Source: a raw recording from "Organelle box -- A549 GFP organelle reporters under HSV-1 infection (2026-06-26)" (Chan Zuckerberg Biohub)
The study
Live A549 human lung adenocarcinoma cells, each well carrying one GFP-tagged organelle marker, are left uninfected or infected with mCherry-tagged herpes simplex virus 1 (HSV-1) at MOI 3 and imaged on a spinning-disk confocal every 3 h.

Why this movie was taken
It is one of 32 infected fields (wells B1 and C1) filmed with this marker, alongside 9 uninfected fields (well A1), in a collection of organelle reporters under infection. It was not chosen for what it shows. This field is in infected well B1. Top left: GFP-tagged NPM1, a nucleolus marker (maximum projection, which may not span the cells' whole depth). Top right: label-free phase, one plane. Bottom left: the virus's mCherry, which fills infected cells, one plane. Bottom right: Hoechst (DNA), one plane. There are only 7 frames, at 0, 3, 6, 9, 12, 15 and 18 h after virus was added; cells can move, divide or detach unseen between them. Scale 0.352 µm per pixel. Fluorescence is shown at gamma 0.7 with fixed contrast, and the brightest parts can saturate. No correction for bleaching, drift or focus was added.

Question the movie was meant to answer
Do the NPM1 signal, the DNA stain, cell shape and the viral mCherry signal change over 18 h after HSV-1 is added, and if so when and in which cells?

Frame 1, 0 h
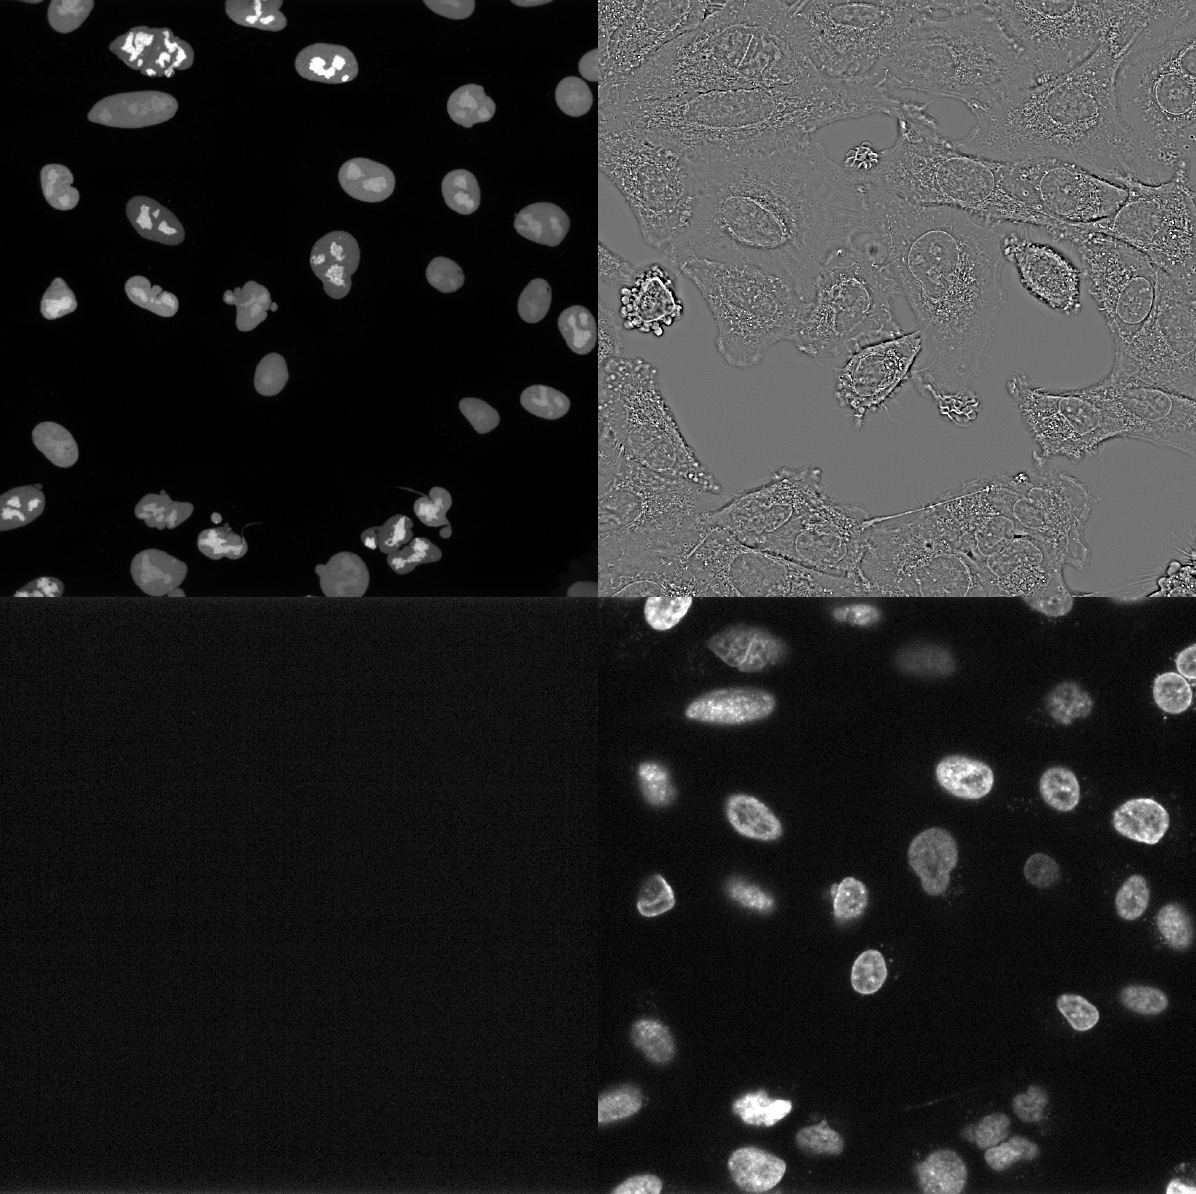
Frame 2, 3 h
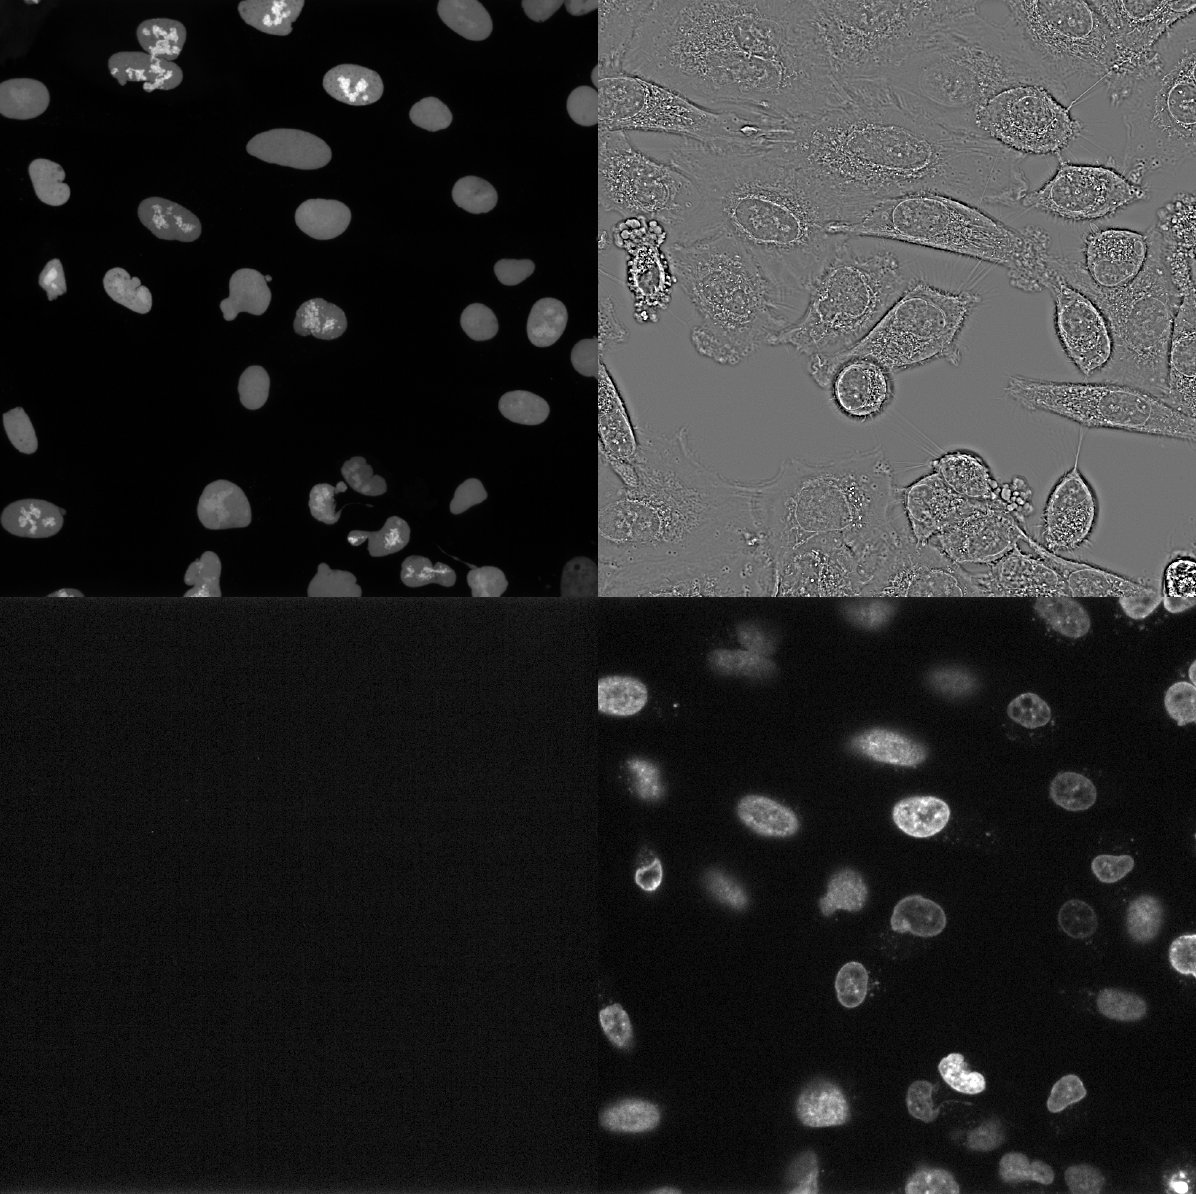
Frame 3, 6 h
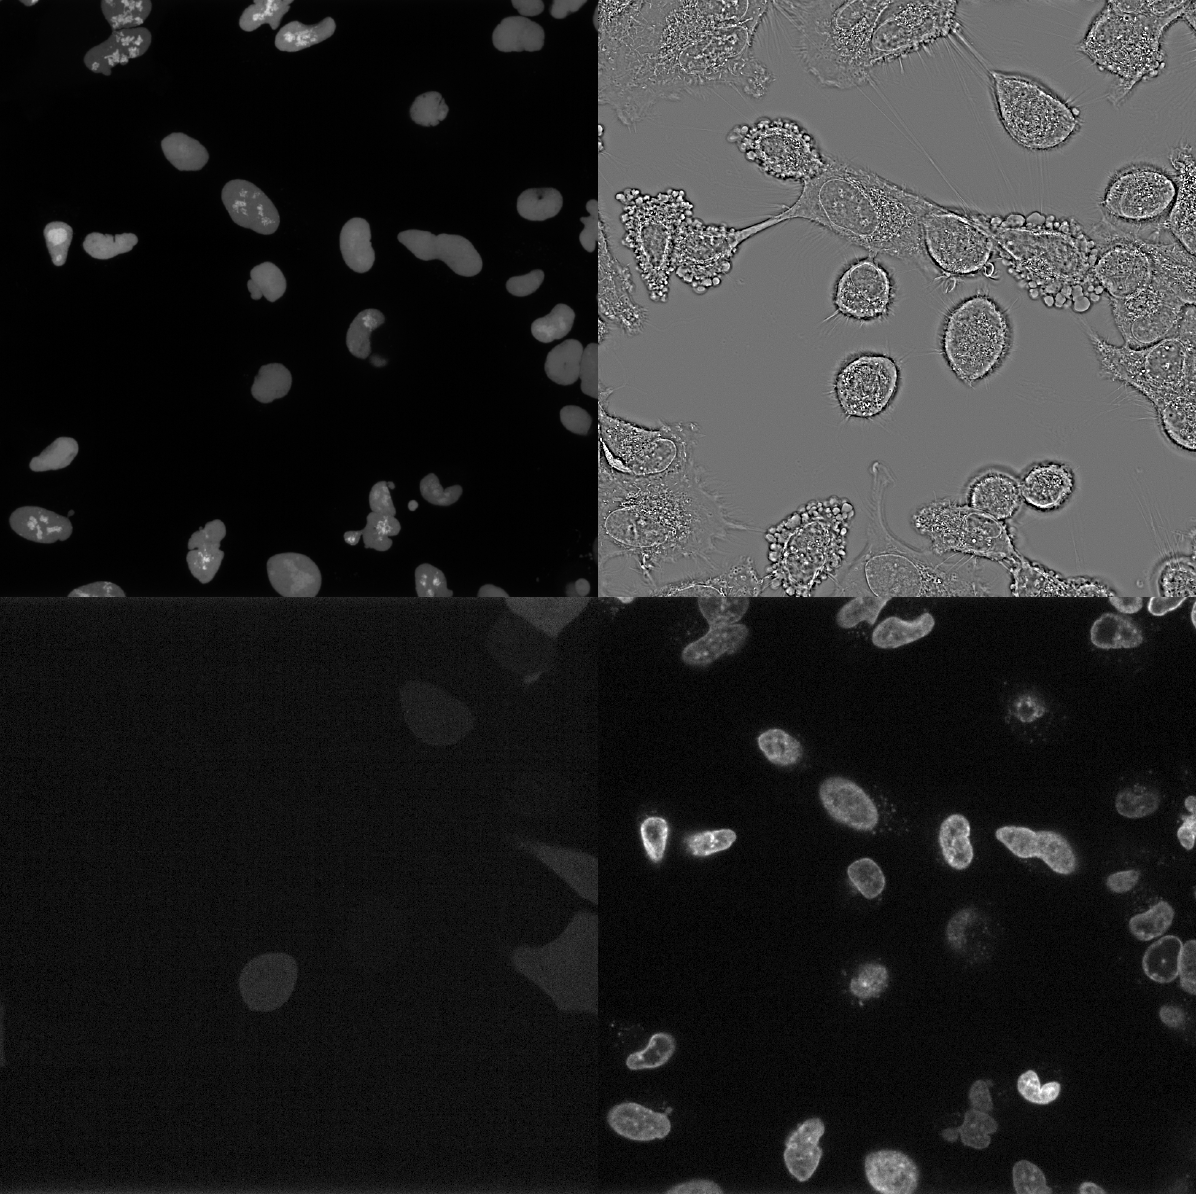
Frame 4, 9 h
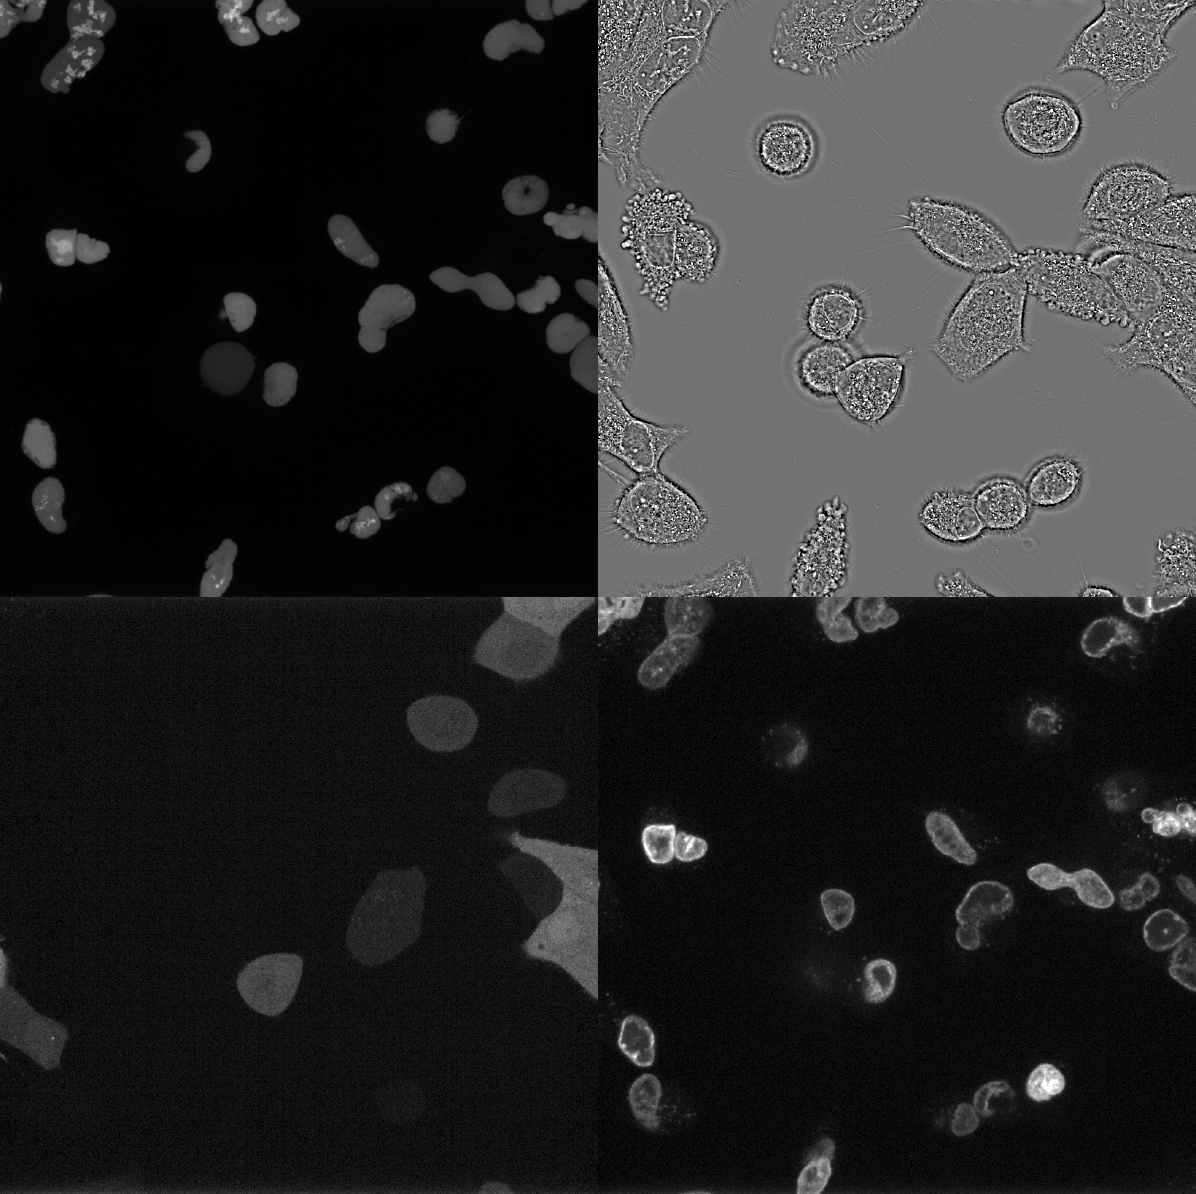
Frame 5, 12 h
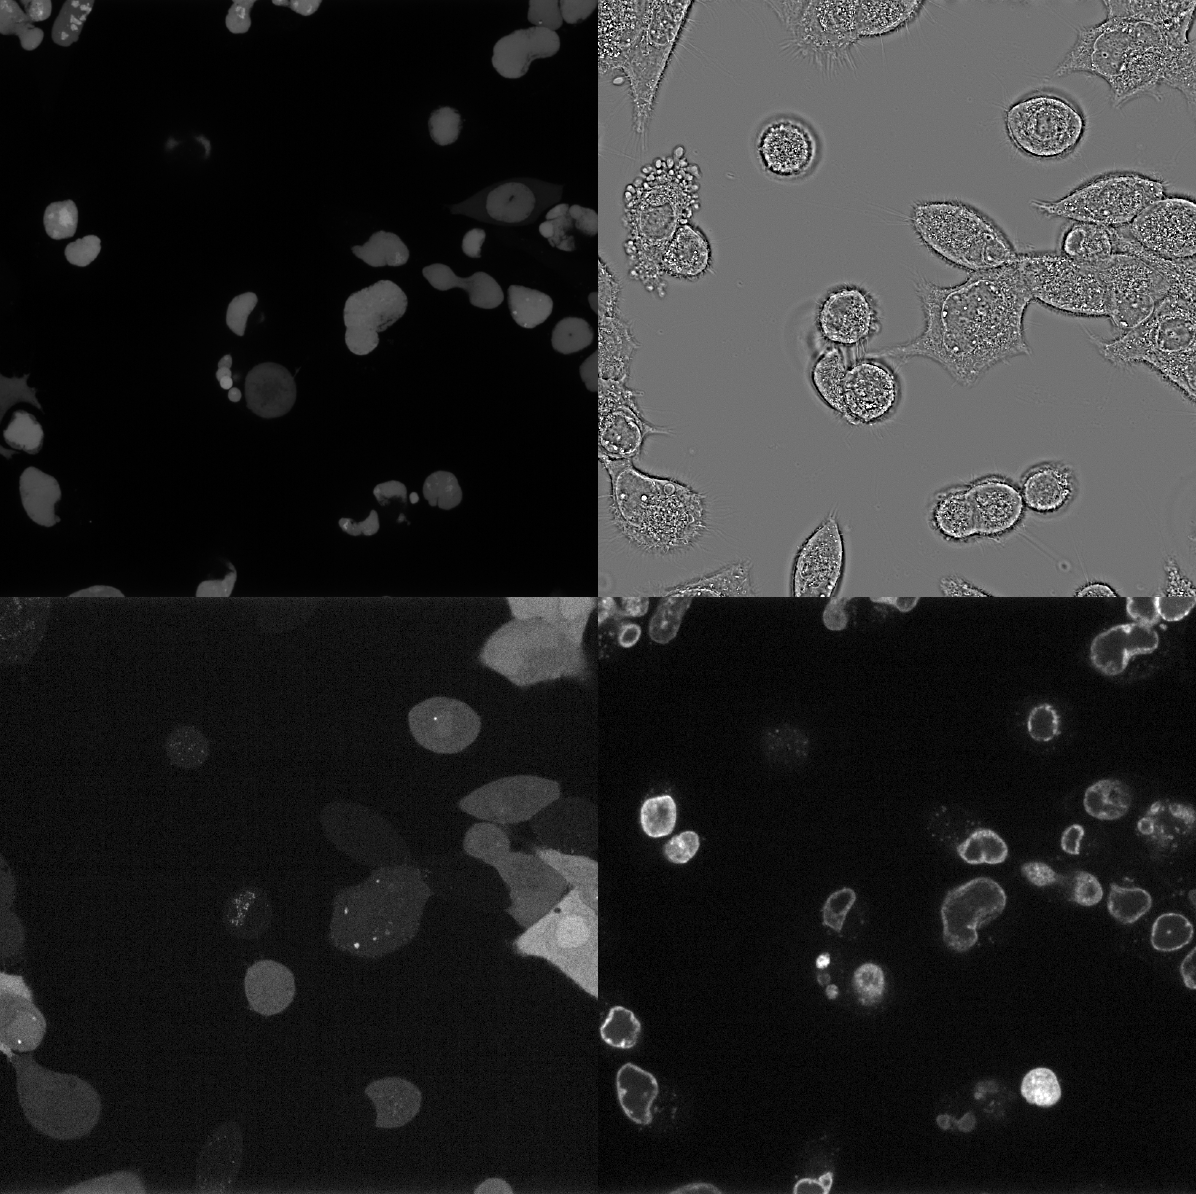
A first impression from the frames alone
NPM1 leaves nucleoli hours before the viral reporter is detectable, and not in every cell. Seen: the share of nuclei with clumped NPM1 falls from about 94% to 47% between 0 and 3 h with no mCherry above background. Two cells traced by position had diffuse NPM1 at 3 h and mCherry at 6 h. Other cells (lower-left, top-left) lost their last clumps only as mCherry appeared. Known: HSV-1 UL24 can disperse NPM1, and nucleolar stress or Pol I inhibition can do so too. Inference: a very early infection step, or an inoculum effect, disrupts nucleoli in a fast subset while others take a slower route. The reporter's detection lag and the weaker nucleolar contrast already present at 0 h limit this.

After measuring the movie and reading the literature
Infected cells' nucleoli lose NPM1 before virus glows
After herpes simplex virus is added, the protein NPM1 leaves the nucleolus within 3 hours in many cells, before the virus's red reporter can be seen, and every tracked nucleus that went completely smooth by then had only weakly concentrated NPM1 in the first image.

No mock inoculum, inactivated virus, UL24-null virus or immediate-early reporter was filmed. What follows therefore establishes timing and pattern, not cause.

NPM1 normally concentrates in the nucleolus. In this field the number of diffuse nuclei rises from 4/26 to 12/26 between 0 and 3 h, while 0/26 exceed the mCherry threshold; the first positive nuclei appear at 6 h. Across four infected fields 78/96 tracked nuclei lost more than 15% of their excess nucleolar NPM1 in 3 h, against 5/31 in two uninfected fields. Complete loss varies: it is strongest here and barely rises in C11 (2/35 to 3/37).

The two routes of the first reader look largely like a difference in starting state. Uninfected nuclei form weakly and strongly NPM1-concentrating groups, and 23/24 control tracks ended in the group where they began. In infected fields 14 of 32 weak nuclei became newly diffuse by 3 h and 0 of 62 strong ones did. Strong nucleoli became ragged and dim instead. Weak nuclei start nearer the cut, but equal proportional loss predicts about 8 new diffuse nuclei (5-11), not 14. Against this, 11 of the 14 are in well B1, and C11 shows no class difference in fractional loss. Because infected nuclei already had lower contrast at 0 h, I cannot say their class was fixed before virus arrived.

Could the images have produced it? A maximum projection adds overlying nucleoplasm and lowers contrast, and may miss depth, but it keeps the brightest voxel, so smooth nuclei need loss of the bright body or its absence from the stack. Loss persists in nuclei of stable area, blurring did not mimic it, and controls share the projection and contrast. Saturation understates loss in strong nuclei. mCherry is one plane, so faint reporter could be missed; 'before mCherry' means before detectable mCherry. Three-hour gaps limit identity and onset.

Loss before reporter is not loss before viral expression: ICP0 appears at 2-3 hpi in another reporter virus. Per-cell coupling was not established: diffuse nuclei at 3 h were positive at 6 h in 4/17 cases against 6/70 (p=0.10), with a weak rank correlation (p=0.03, uncorrected), gone by 12 h.

HSV-1 dispersal of NPM1, involving UL24, is known. The nearest opened paper puts marked change after 8-14 h. What remains new is the earlier onset and its dependence on starting contrast. The deciding experiment is 10-15 min imaging from before inoculation, with mock, inactivated and UL24-null arms and an immediate-early reporter.

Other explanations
1. Normal immediate-early/early expression with a slow or dim mCherry (about 0.65; compatible with the above). For: another reporter virus shows ICP0 at 2-3 hpi (PMC7948757). Untested.
2. Inoculum or virion effect without viral expression (about 0.25). For: early, widespread, lower contrast at 0 h. Against as a full account: progression to 18 h, when 114 of 117 remaining non-edge nuclei are mCherry-positive. These are survivors in the field, and becoming positive later does not show what acted at 3 h. No control for it.
3. Pure threshold effect, equal proportional loss (about 0.35). For: C11 has no class difference; log2 changes are similar. Against: 14 newly diffuse vs 8 expected.
4. The low-contrast nuclei are simply infected faster. 0 h class did not predict mCherry at 6 h (4/22 low, 5/42 high). Diffuse at 3 h: 4/17 vs 6/70 positive at 6 h, p=0.10; at 9 h 5/11 vs 16/45, p=0.73; rank correlation at 6 h -0.24, p=0.03, uncorrected. Neither shown nor excluded.
5. Well A1 differs from B1/C1 (about 0.05). All controls are one well, but the fall is within tracked nuclei over time.
6. Focus, rounding, bleaching, projection (below 0.05). See report.
7. What the classes are: mixed reporter expression or cell-cycle stage. Untested; low nuclei in controls are smaller (1444 vs 1641 px) with lower total GFP.

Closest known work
Nearest: PMC2885023 (opened at passages). Fixed HSV-1-infected cells; at 7 h p.i. B23.1/NPM1 still marks nucleoli, and it states B23.1 is not markedly affected until after 8-14 h p.i., comparable to Calle 2008 (not opened). Same: NPM1 leaves nucleoli. Different: here loss by 3 h, in live A549 with tagged NPM1, ranked by starting contrast.
PMC3019417 (opened in full): UL24 is involved in, and sufficient for, B23 redistribution. No onset time or cell classes in this abstract.
PMC10535440 (opened at passages): UL24 and nucleolin dispersal scored at 18 hpi, UL24 localisation at 9 and 18 hpi.
PMC7948757 (opened at passages): ICP0/gC reporter at MOI 3, ICP0 visible at 2-3 hpi, mixed stages; passages read do not describe nucleoli.
PMC10974419 (abstract only): incoming VP22 in nuclear matrix at 1 hpi.
Left as new, as far as searched: the earlier timing, and dependence on starting NPM1 contrast.

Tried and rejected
- Diffuse NPM1 at 3 h as a per-cell predictor of mCherry: not established.
- Blur: sigma up to 6 px made 0% of nuclei in control A4 diffuse.
- Cell rounding: loss persists in area-stable nuclei.
- Retention in saturated nuclei is biased; repeated on unsaturated ones.
- My first report gave the wrong 0 h position for the central cell and counted an unopened control folder; both corrected.
- Links are conservative nearest-neighbour matches. Crops of the 16 diffuse pairs look plausible, but identity over 3 h gaps cannot be proven. Onset lag per cell is not measurable at this interval.

